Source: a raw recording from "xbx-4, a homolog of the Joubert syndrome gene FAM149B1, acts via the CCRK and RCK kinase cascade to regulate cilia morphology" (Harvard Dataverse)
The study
The authors film GFP-tagged XBX-4 in sensory cilia (amphid, phasmid and AWA) of live wild-type and dyf-18 mutant worms, and make kymographs and particle velocity measurements. DYF-18 is the worm CCRK kinase.

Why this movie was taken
It is one of many recordings made to look for particle movement in cilia. The deposit includes both those used for kymographs and those filed as not moving or discarded, so movement should not be assumed here. This one shows the head of a dyf-18 mutant, imaged at the amphid cilia. Grey is GFP::XBX-4, expressed from the xbx-4 promoter (promoter and tag order inferred from the file name); dendrites and tissue autofluorescence may also appear. Single plane, one channel (488 nm), 512 x 512 px, 0.133 µm per pixel; 219 frames, 0.301 s apart, 0 to 65.6 s. No stimulus is recorded; age, immobilisation and body orientation are unknown. Lightly smoothed, fixed contrast with gamma 0.5 (bright spots may clip), no bleach correction. Probably motion-aligned by the authors, so shifting black borders and whole-image jumps or rotations may be artefacts.

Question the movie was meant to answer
Does GFP::XBX-4 move along amphid cilia in a dyf-18 mutant, and if so in which direction and how fast?

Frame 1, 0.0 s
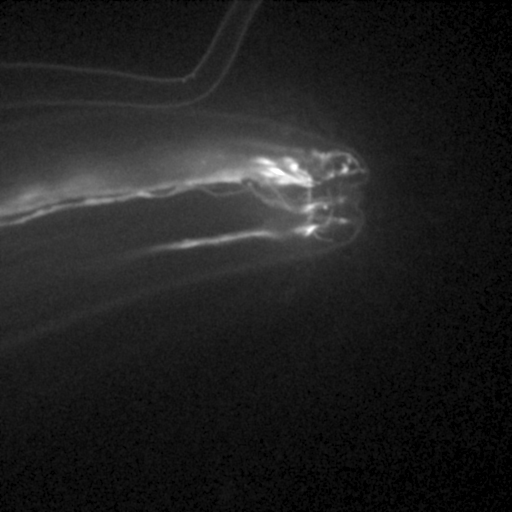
This is the front of a worm's head, where the amphids sample chemicals. Each amphid's neurons send dendrites to the nose, and most end in cilia running through a glial channel that opens to the outside. Intraflagellar transport (IFT) builds and maintains these cilia: in wild-type worms, kinesin-II and OSM-3 carry trains outward at about 0.7 µm/s, rising to about 1.3 µm/s where OSM-3 works alone, and dynein-2 returns them. DYF-18, the CCRK kinase, probably acts through the MAK-like kinase DYF-5 to restrain cilium length and regulate IFT motors. The experiment asks whether XBX-4 still travels along cilia without DYF-18.

GFP::XBX-4 fills the dendrites, which run forward as a bright fasciculated bundle with a few strands separating from it, while a second bundle on the other side of the head is only partly in the focal plane. The protein is most concentrated near the nose, where short streaks converge forward over about 8 µm, probably amphid cilia and their swollen bases. The thin, curled processes and bright spots at the lips might be distal or misshapen cilia, other sensory endings or cuticle autofluorescence. Abundant dendritic signal does not itself show a ciliary entry defect, and one frame cannot reveal transport.

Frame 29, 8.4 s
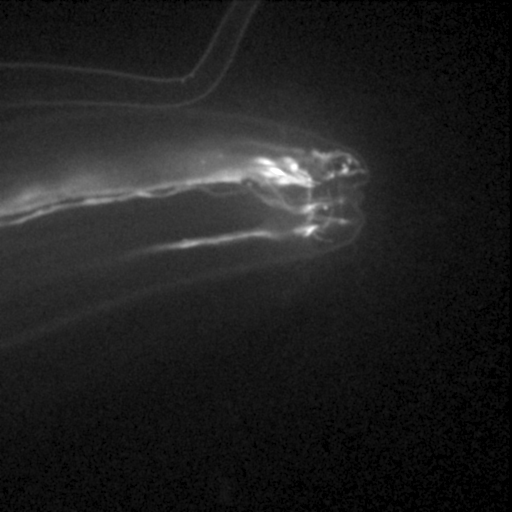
The GFP::XBX-4 pattern holds steady in these mutant neurons. The dendritic bundles, the bright convergent streaks of the presumed ciliary region and the spots at the lips keep their positions over 8 s, and no spot can be followed outward or back. At wild-type speeds a train would cover about 6 to 11 µm in this time, roughly the length of the streaks, so the brightest signal is a persistent pool and not one travelling cluster. That pool might be anchored, or it might exchange molecules continuously without changing shape.

This does not rule out IFT. Trains carrying a small share of XBX-4 could be hidden by the bright, overlapping cilia, and successive trains are hard to tell apart at this sampling.

The thin curved processes at the less focused side of the lips look fainter by 8.4 s. A slight focus change or bleaching is likelier than XBX-4 leaving them, since their outlines do not retract.

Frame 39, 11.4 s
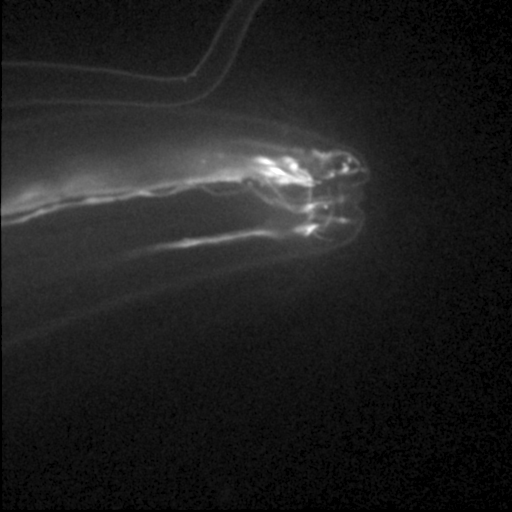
The dendrites and presumed cilia still hold GFP::XBX-4 in an unchanged pattern, with no resolvable transport over these 3 s. A train at wild-type IFT speed would advance about 2 to 4 µm, a quarter to half the length of the bright ciliary streaks, yet the streaks keep their shape and spacing. Farther back, the brighter stretches of the dendrites stay where strands touch or cross, so they probably reflect overlapping or thicker dendrites, not travelling cargo. The slight displacement is shared by the whole head and its surroundings, so it is drift or alignment.

The thin arcs at the less focused side of the lips can still be traced at 11.4 s and keep their length, but the shortest of them has not regained its first brightness. The main pool in the streaks has lost only about 1 to 2% by now, so bleaching alone explains little of that dimming and a small focus change remains likelier. Dim particles could still be moving within the steady pool, so this interval cannot tell absent IFT from IFT that carries little detectable XBX-4.

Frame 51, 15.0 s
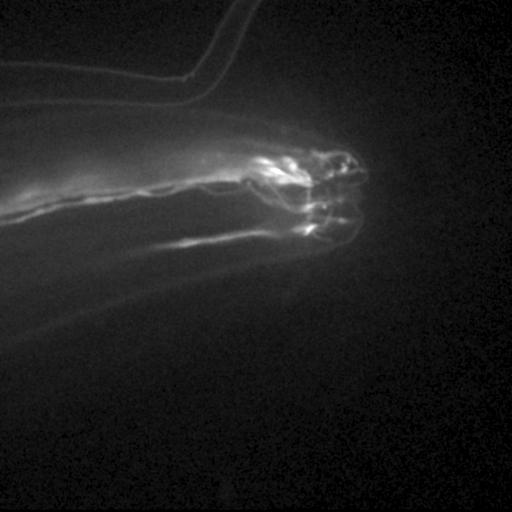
GFP::XBX-4 stays where it was in the dendrites and presumed cilia, and no cargo can be followed in either direction. The isolated spots and thin processes at the lips are more informative here than the crowded ciliary streaks, because less signal overlaps them. A particle moving at wild-type IFT speed would cover about 2.5 to 4.7 µm in 3.6 s, yet these spots keep their places relative to the lip outline and to one another. They are therefore not trains in steady transit, and are more likely fixed accumulations, endings seen end-on or autofluorescence.

The thin arcs also neither lengthen nor shorten, as expected if any cilium remodelling in the mutant is slower than this. The small displacement is shared with the neighbouring outline, so it is drift. Weakly labelled trains within the streaks remain possible.

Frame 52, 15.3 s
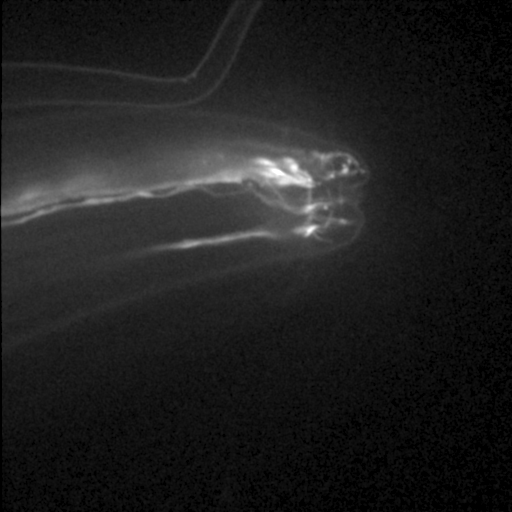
GFP::XBX-4 does not visibly redistribute in these mutant neurons over this single 0.3 s step. The dendritic strands keep their crossings and brighter stretches, and the presumed cilia and lip spots keep their spacing.

The whole head jumps by only about 0.15 µm, partly forward and partly sideways, but so do the faint outlines beside it, and a dark margin opens behind, so this is alignment or stage movement and not dendritic or ciliary transport. The size matters because a train at wild-type IFT speed would advance about 0.2 to 0.4 µm in this time, not much farther. Uncorrected, such a jump could pass for one step of outward movement, so real transport would have to shift a particle relative to its own cilium over several frames.

No particle does so here, but a step this close to the resolution limit adds almost nothing for or against IFT of XBX-4 without DYF-18.

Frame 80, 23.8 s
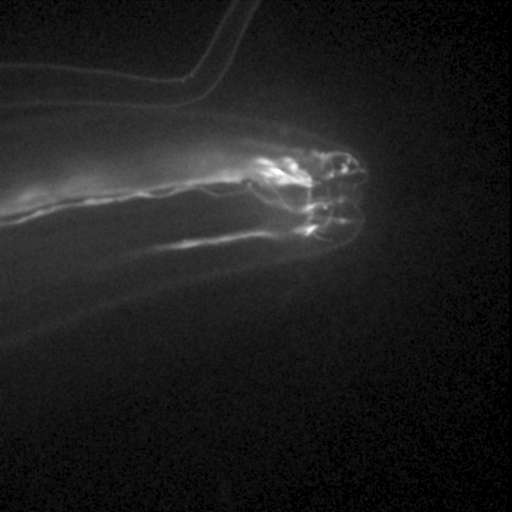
GFP::XBX-4 keeps the same distribution in the dendrites and presumed cilia over these 8.5 s, and no particle can be followed outward or back. The nose itself tilts, though. From about 18.5 s its tip turns by roughly 1° toward the first amphid's side, holds for about 2 s and largely returns by 23.8 s. The lip spots of both amphids move together by 0.1 to 0.2 µm while the first amphid's streaks stay put, so sensory endings are being carried by the tissue, probably by weak head-muscle activity or a passive tilt. Such a tilt also changes how sharply the lip rim and its spots are focused.

About 24 s have now passed, probably longer than an IFT round trip through an 8 µm cilium at wild-type speeds. The ciliary streaks have neither emptied nor visibly built up at one end over that time. They have dimmed by about 7%, close to the 5% lost by the dendrites and body background, as bleaching would do. XBX-4 is therefore either retained there or exchanged with inflow matching outflow. A steady pool cannot distinguish these; photobleaching part of a cilium and watching recovery could.

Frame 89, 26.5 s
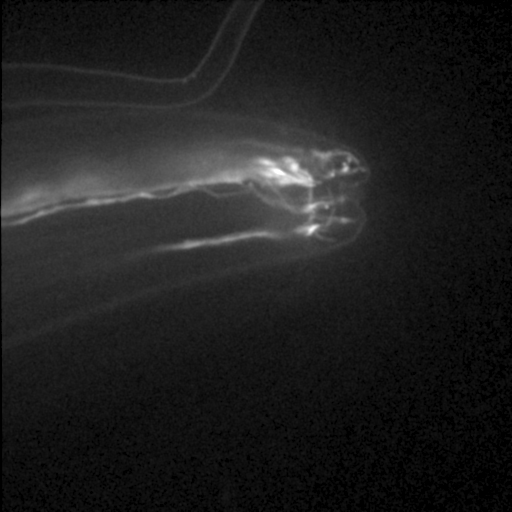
The mutant dendrites and presumed cilia keep their GFP::XBX-4 pattern over these 2.7 s, with no particle advancing or returning. Along the main dendritic bundle, the crossings, gaps and brighter stretches stay in register, and the fine strand that separates near the cilia keeps its course. A small forward shift of about 0.2 µm is shared with the faint outlines beside the head, so it is again drift or alignment. In the last half second the nose tip also begins a second slight tilt toward the first amphid's side, with the lip spots of both amphids moving together.

The dendrites' stability says something about the pool there. A local excess of freely diffusing, protein-sized molecules would probably spread over several micrometres within this time, yet the brighter stretches neither broaden nor fade. They are therefore better explained by dendrite thickness and overlap, or by bound XBX-4, than by loose clumps of protein. An evenly distributed soluble pool could still be moving rapidly without showing it, and could supply the cilia. Ciliary transport of XBX-4 without DYF-18 remains neither demonstrated nor excluded.

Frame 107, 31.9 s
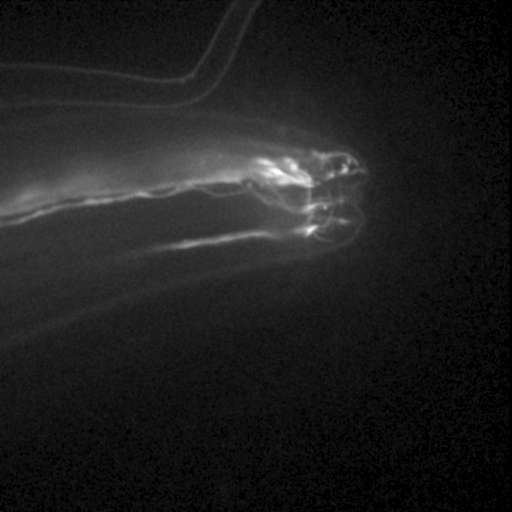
GFP::XBX-4 stays in the same pattern in the mutant dendrites and presumed cilia, although a train at wild-type IFT speed would cover about 4 to 7 µm in these 5.4 s. The dendrites offer a clearer view than the crowded cilia. In other work, the ciliary channel OCR-2 is driven along dendrites toward the ciliary base (PMC9300729), but here no bright cluster travels along a strand, and the crossings and bright stretches stay in register. XBX-4 therefore probably does not reach the cilia mainly in large, bright packets; diffusion or dim carriers remain possible.

The nose holds a tilt of roughly 1° toward the first amphid's side until about 29 s and has mostly straightened by 31 s. Both amphids' lip spots travel back together by 0.1 to 0.2 µm, so this is movement of the tip as a whole, from weak muscle activity or a passive tilt, and it can change how much of a thin lip process lies in focus. Neither the rim nor the short arcs inside it grow or retract. The small backward shift is shared with the outlines beside the head.

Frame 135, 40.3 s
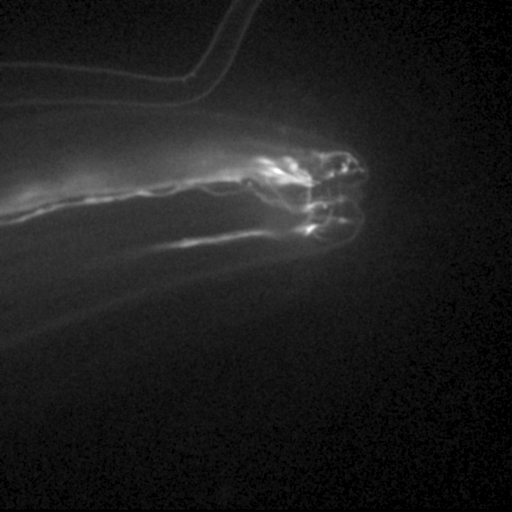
GFP::XBX-4 keeps its distribution in the mutant neurons for another 8.4 s, with no cluster advancing or returning. The streaks of the presumed cilia, the fine strands below them and the crossings along the dendrites all stay in register, and the whole head shifts sideways by about 0.15 µm together with the outlines beside it.

The second dendritic bundle is useful here because little else overlaps it. Its bright stretch keeps the same tapered ends, so it is better read as the part of the bundle lying in focus than as a mass of XBX-4 moving toward the nose.

A short curved process beside the second amphid's presumed ciliary spot dims by about a fifth, while the lip rim around it barely changes and the process keeps its outline. Loss of focus on that one ending is likelier than retraction. The brightest streaks may clip, so a passing train that added modestly to their signal could go unseen; XBX-4 transport without DYF-18 remains unresolved.

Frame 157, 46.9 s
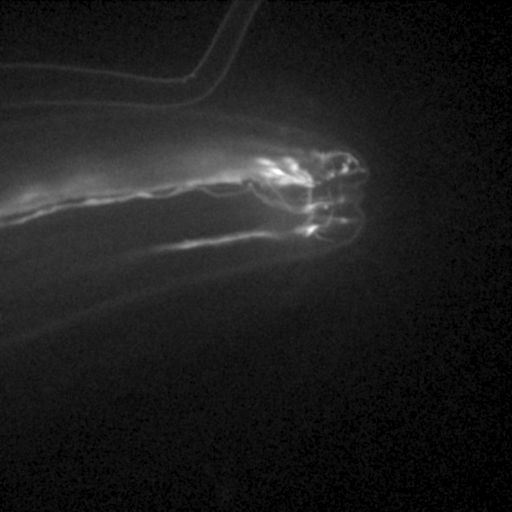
GFP::XBX-4 stays in the same places in the mutant neurons over these 6.6 s, although a train at wild-type IFT speed would cover about 5 to 9 µm. The ciliary streaks, the fine strands below them and the dendrite crossings stay in register, and no particle can be followed in either direction.

The second bundle now shows slightly more signal in the gap between its front end and the bright spot at the lips. Its rear does not advance and no cluster crosses the gap, so a small tilt or focus change is likelier than XBX-4 flowing forward. The alignment suggests that the spot is probably the ciliary region or ciliary bases of the other amphid, seen partly in focus. It sits apart from the crowded streaks and also sends out no visible cluster, so the lack of resolvable transport is not only a matter of overlap on one side. Faint trains remain possible.

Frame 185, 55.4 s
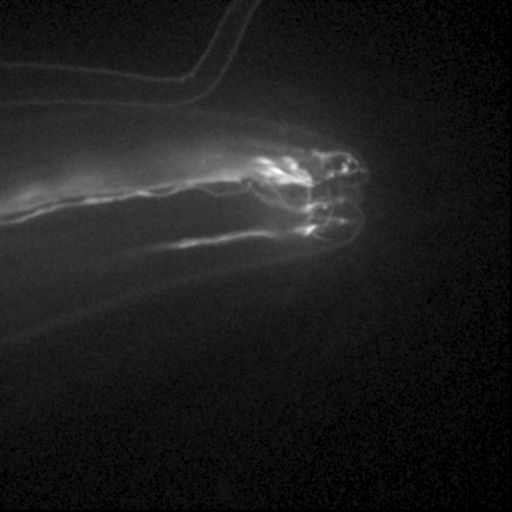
GFP::XBX-4 keeps its pattern in the mutant neurons for another 8.5 s, and no cluster can be followed toward the lips or back. The ciliary streaks, the fine strands below them and the dendrite crossings all stay in register while the head shifts slightly together with the outlines beside it.

The only hint of change is in the second bundle, whose faint rear end is slightly dimmer and looks shorter. Its front end has not advanced, and the presumed ciliary spot ahead of it neither grows nor sends out a cluster. XBX-4 moving forward in bulk should have changed the front too, so the bundle's rear probably tilted slightly out of focus, with bleaching a possible contributor.

After 55 s, the persistent arrangement favours a stable or steadily replenished pool over slow net redistribution between dendrite and cilium. Brief, weakly labelled trains within it remain possible.

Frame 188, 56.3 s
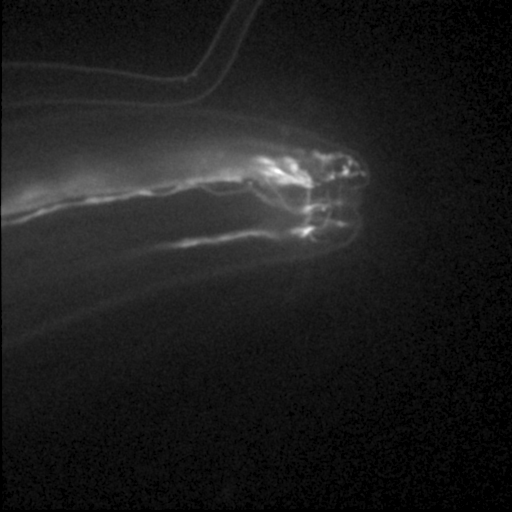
The worm's nose begins to bend toward the second amphid's side over this 0.9 s, taking the sensory endings of both amphids with it. It turns by about 2.5° to 3°, mostly after 55.7 s. The lip spots of both amphids swing sideways by 0.25 to 0.35 µm, and on the second amphid's side, the inside of the bend, the rim and endings also draw back by 0.25 to 0.4 µm. Shortening on the inner side is what a weak contraction of the head muscles there would do, although a passive tilt could look similar.

The presumed ciliary spot of the second amphid moves back by about 0.4 µm, with its front and rear edges together and its length unchanged. This could be mistaken for returning XBX-4, but it is slower than retrograde IFT (1.1 to 1.35 µm/s in wild type; PMC3112216), no separate particle leaves the spot, and the surrounding lip moves with it. Tissue movement therefore explains it.

The first amphid's streaks appear still partly because they lie near the pivot and the recording seems aligned to them; the outlines beside the head shift the other way. Their GFP::XBX-4 pattern and that of the dendrites are kept, so transport remains unresolved.

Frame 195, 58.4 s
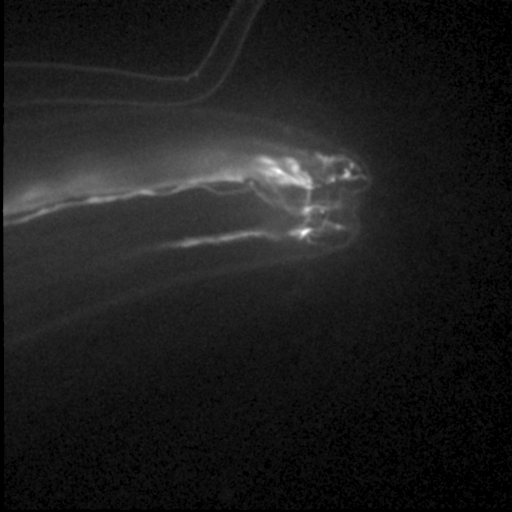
The nose keeps bending toward the second amphid's side over these 2.1 s and then slows, reaching about 5° from its resting direction near 58 s. The inner side draws back by another 0.4 µm, the lip spots of both amphids swing a further 0.4 µm sideways, and the short process inside the inner lip is carried along. Both lips move as parts of one turning tip, so a weak head-muscle contraction on the inner side is the likeliest cause; a passive tilt remains possible. The inner side's rim changes shape and a cleft between neighbouring lips becomes clearer, as folding or refocusing would produce.

The presumed ciliary spot of the second amphid tests for retrograde transport. Returning XBX-4 at dynein-2 speed would have gone roughly 2 to 3 µm farther, yet the whole spot moves back only about 0.4 µm, in step with the rim, keeps its length and sends no cluster into the gap to the dendrite. This strengthens the tissue explanation.

The first amphid's streaks and the dendrites keep their GFP::XBX-4 pattern, while the outlines beside the head shift forward relative to the streaks, so the nose as a whole has also drawn back slightly. Faint IFT remains unresolved.

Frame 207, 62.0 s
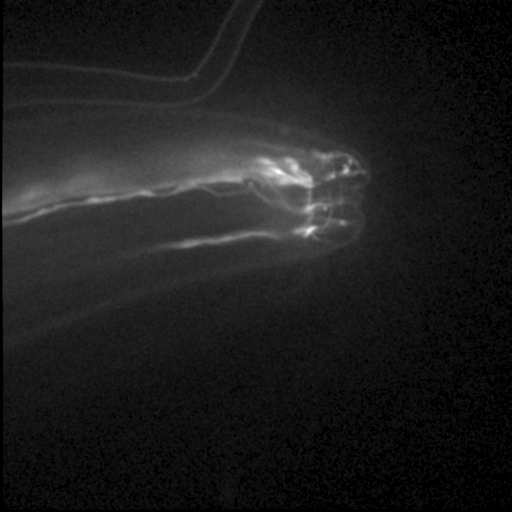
The nose holds its bend until about 60 s and then straightens over the next 2 s, reversing the turn that began near 55.7 s. By 62.0 s about four fifths of the 5° is undone. The inner rim moves forward by about 0.6 µm and the lip spots of both amphids swing back by about 0.5 µm. A bend that lasts some 6 s and recovers along the same path fits a passing head-muscle contraction, although a passive tilt is not excluded. A curved process between two lip spots becomes clear from about 60.2 s, and fine processes reappear beside the presumed ciliary spot, which had lost contrast during the bend. They are better explained by endings tilting back into focus than by cilium growth.

The presumed ciliary spot and the front of its dendritic bundle shift forward with the rim, by about 0.75 and 0.45 µm. Anterograde XBX-4 transport should instead move a particle along a cilium while its base stayed put, and no such particle is seen.

The first amphid's ciliary streaks and dendrites keep their GFP::XBX-4 pattern. Faint trains remain possible, especially where tissue movement of this size could hide them.

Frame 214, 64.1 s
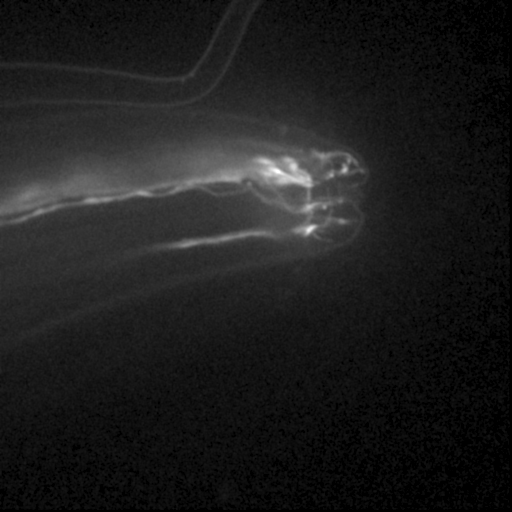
The nose settles back at its resting angle over these 2.1 s. The last degree or so of the bend is undone by about 62.6 s, after which the lips of both amphids neither turn nor draw back again, and the second amphid's rim forms a sharper, more continuous loop. The fine processes beside the presumed ciliary spot remain visible without lengthening, which supports the view that they tilted into focus and did not grow. This pause fits the end of a weak muscle contraction or passive tilt, though the movie cannot separate the two.

With the tissue steadier, GFP::XBX-4 is easier to judge. A train at wild-type IFT speed would cover about 1.5 to 2.7 µm, yet no cluster leaves the presumed ciliary spot or travels along the processes around it. The dendrite crossings and bright stretches shift back by about 0.3 µm together with the outlines beside the head, so that is drift or alignment. Faint XBX-4 trains remain possible.

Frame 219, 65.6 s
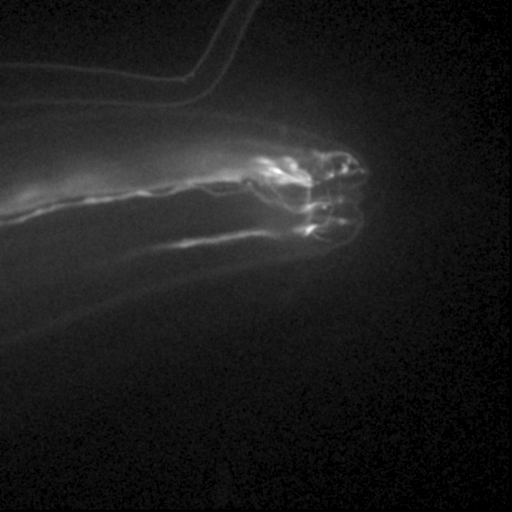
The nose stays at rest over the last 1.5 s. The lips and endings of both amphids keep their positions to within about 0.1 µm, and the small changes in how clearly the second amphid's rim and its neighbouring cleft show are no larger than ordinary focus and noise fluctuations, so no second bend has begun.

GFP::XBX-4 also keeps its pattern in the dendrites and presumed cilia. A train at wild-type IFT speed would cover about 1 to 2 µm, but no cluster leaves the presumed ciliary spot or the opposite amphid's streaks.

Over the whole 65.6 s, XBX-4 persists at the presumed cilia without DYF-18, with no resolvable transport, so no direction or speed can be assigned. The streaks have dimmed by about 18% and the dendrites by about 12%, gradually and without changing shape, which is close to what the body background loses and so is probably bleaching. The pool may be anchored or steadily replenished. Imaging fewer, sparsely labelled cilia might reveal weak trains, while photobleaching recovery would test exchange; a matched wild-type recording is needed to attribute the lack of visible movement to the mutation.

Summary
Amphid neurons extend dendrites to the nose, where IFT normally builds and maintains their cilia; CCRK kinases such as DYF-18 probably help restrain cilium length and regulate the motors. In this dyf-18 mutant, GFP::XBX-4 fills two dendritic bundles and is most concentrated in short convergent streaks near the nose, probably cilia and their swollen bases.

From 0 to 55.4 s this pattern persists. Dendrite crossings and ciliary streaks stay in register, and no cluster can be followed either way, although a wild-type train could cross the streaks in about 6 to 11 s. Whole-head shifts of 0.1 to 0.2 µm, as at 15.3 s, are shared with outlines outside the head and are drift or alignment. The nose also tilts by about 1° toward the first amphid's side at about 18.5 to 23.5 s and 26 to 30 s.

From about 55.7 s the nose bends toward the second amphid's side, reaches about 5° near 58 s, holds until about 60 s and is straight again by about 62.6 s. Endings of both amphids are carried with it, probably by a weak head-muscle contraction, possibly by a passive tilt. It then stays at rest. Over the whole movie the streaks lose about 18% of their signal without changing shape, probably by bleaching. XBX-4 is therefore either retained at the cilia or replenished about as fast as it leaves.

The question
The movie answers the question only partly. It shows that GFP::XBX-4 is present at the presumed amphid cilia without DYF-18, but no particle can be followed along them, so neither direction nor speed can be assigned. Along the streaks, the second amphid's spot and the dendrites, movement outward is no more common than movement back before the nose bends. Regularly spaced particles adding about 5% to the local signal at 0.9 µm/s should have stood out; fainter or rarer ones could be missed. The backward shift of the second amphid's spot at 56.3 s resembles retrograde movement, but the whole spot moves only about 0.4 µm in 0.9 s, together with the lip, and returns when the nose straightens. Overlapping cilia, clipping of the brightest points and one focal plane could hide weak trains, so absence of transport is not shown. A companion wild-type recording, examined the same way, also shows no clear travelling particles, and a second drifts too much to judge, so the mutation cannot be held responsible.

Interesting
1. XBX-4 is abundant along the dendrites, in a pattern that neither drains nor builds up. This could be a soluble or membrane-bound reserve supplying the cilia, or excess from transgene expression. The pattern is clear; its cause is uncertain. Endogenous tagging, compared with wild type, and photobleaching of dendrites and cilia would separate these.

2. Thin processes curl and loop at the lips, and one crosses between the two amphid regions. They might be misrouted or overlong mutant cilia, endings of other sensory neurons, or cuticle autofluorescence. Confidence in any one identity is low. Z-stacks with ciliary and transition-zone markers, plus worms lacking GFP, would tell.

3. The nose bends by about 5° and recovers within about 7 s, with the inner side drawing back and the lips of both amphids turning together. The first amphid's streaks appear still because they lie near the pivot and the recording seems aligned to them. The bend is well supported, muscle contraction as its cause less so. Imaging muscle calcium with a cuticle marker, with and without a paralytic, would test it.

